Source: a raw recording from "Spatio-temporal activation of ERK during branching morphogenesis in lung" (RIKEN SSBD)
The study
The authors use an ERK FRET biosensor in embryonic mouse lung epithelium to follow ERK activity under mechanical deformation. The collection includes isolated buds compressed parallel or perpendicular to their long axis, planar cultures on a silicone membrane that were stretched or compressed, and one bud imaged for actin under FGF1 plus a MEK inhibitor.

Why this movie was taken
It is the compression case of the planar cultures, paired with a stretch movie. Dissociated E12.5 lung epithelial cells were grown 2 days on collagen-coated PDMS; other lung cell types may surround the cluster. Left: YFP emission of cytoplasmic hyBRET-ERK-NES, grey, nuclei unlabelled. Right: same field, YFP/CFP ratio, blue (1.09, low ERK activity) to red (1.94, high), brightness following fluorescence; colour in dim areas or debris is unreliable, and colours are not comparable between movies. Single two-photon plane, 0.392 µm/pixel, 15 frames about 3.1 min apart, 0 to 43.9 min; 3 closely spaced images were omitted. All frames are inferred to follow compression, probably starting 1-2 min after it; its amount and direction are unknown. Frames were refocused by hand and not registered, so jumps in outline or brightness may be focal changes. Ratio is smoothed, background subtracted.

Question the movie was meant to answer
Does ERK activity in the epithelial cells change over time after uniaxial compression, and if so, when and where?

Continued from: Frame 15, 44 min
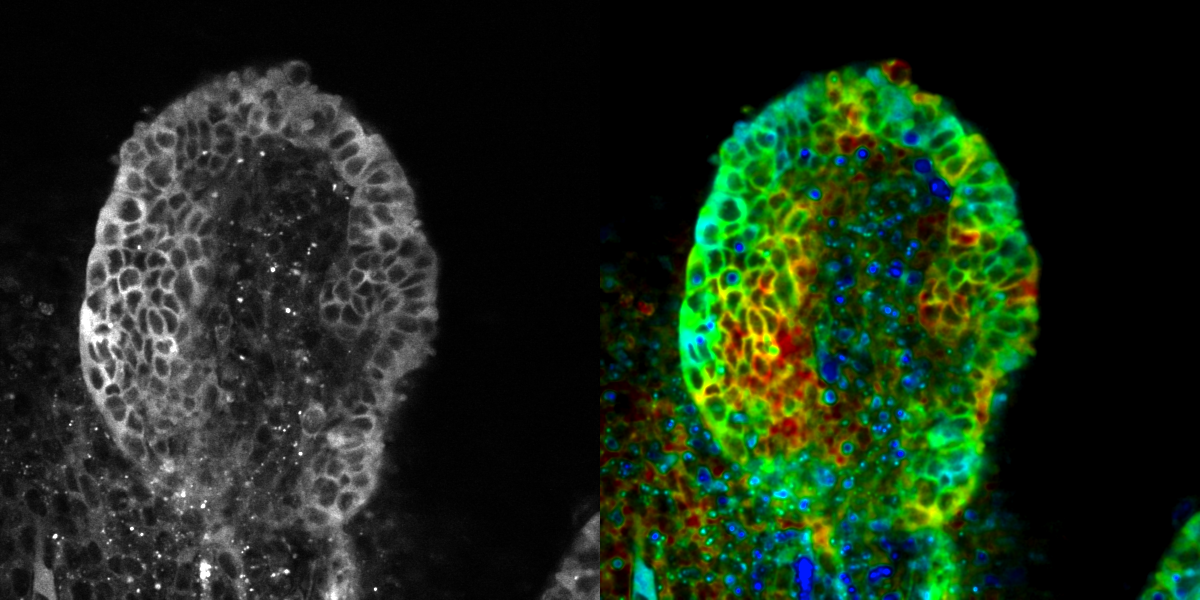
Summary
In this lung epithelium, ERK activity reflects Ras-Raf-MEK input balanced against phosphatases, and the sensor reports that balance within minutes. At 0 min, probably just after compression, activity was high across much of the flank opposite the columnar cells, toward the neck where the cluster meets another epithelial structure, in parts of the tip and in an inner group on the columnar flank. Low-ERK cells were scattered among them.

By 6 min the high domain had fragmented, while the columnar flank had not yet fallen. By 9 min activity had dropped through most of the epithelium, including in cells that could be matched between images.

From 13 to 16 min the outer margins and tip kept falling, while an inner patch of the formerly most active flank and an inner group on the columnar flank steadied and rose slightly. By 19-22 min the decline had stopped or nearly so. From 25 to 44 min the tissue average stayed flat and activity stayed higher toward the interior. Small groups changed separately: an outer-edge cell rose at 13 min, a tip cell at 38 min, and a group at the columnar flank's outer edge steeply at 44 min. The broad initial pattern never returned. Focus shifts make the size of these changes uncertain.

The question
Partly answered. ERK activity changes during the period inferred to follow compression: it falls across most of the epithelium over about 20 min, fastest between 6 and 16 min, then levels off. The 6, 9, 13 and 16 min images show this in matched cells, and 19-22 min, at one depth, shows the levelling. Images of roughly similar depth support a net loss: about 0.13 in ratio from 3 to 19-22 min and 0.16 from 0 to 25 min. The tip lost most, about 0.3. The inner patch lost less, although its starting ratio reached the top of the scale, so its loss is underestimated.

The movie cannot show whether compression caused the fall. In the paired stretch movie, the ratio first rose for about 10-13 min and then also fell, to below its starting level by about 30 min. The early direction therefore differs between the two cultures, which suggests a response to the sign of the strain. A later decline is common to both and could come from adaptation, handling or imaging. The high activity at 0 min could be a baseline, or an early response that then decayed. With one cluster each and no pre-strain images, unstrained control or known axis, cause and direction remain open.

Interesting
1. Inner cells keep higher ERK activity than outer cells on both flanks, and between 9 and 16 min inner cells rose slightly while outer cells fell. The columnar flank's inner group is high at both 0 and 31 min, so this bias may partly predate compression. Ligand access or strain could explain it. Confidence is moderate, because depth and dim signal interfere. Z-stacks with a phosphorylation-dead sensor, plus FGF or EGF receptor inhibitors, would test it.

2. The low-ERK group at the shoulder stays relatively low through most of the movie, perhaps a distinct cell state or stronger phosphatase activity. Confidence is moderate; focus varies. Tracking cells in 3D, then staining for SOX2, SOX9 and DUSP6, would test this.

3. A rounded cell protrudes from the tip in every image from 3 to 22 min, and reappears dimly later. Its ratio stays above that of most neighbours from 9 to 22 min as the tip falls. It may be loosely attached or being extruded slowly. The sensor is built on EKAREV [PMC5997707], which also responds to CDK1 in mitosis [PMC8548211], so a rounded cell's high ratio need not mean ERK. Here the dark nucleus persists for about 20 min, which argues against mitosis. Confidence is low. Nuclear and caspase reporters, a CDK1-insensitive sensor and faster 3D imaging could distinguish these.

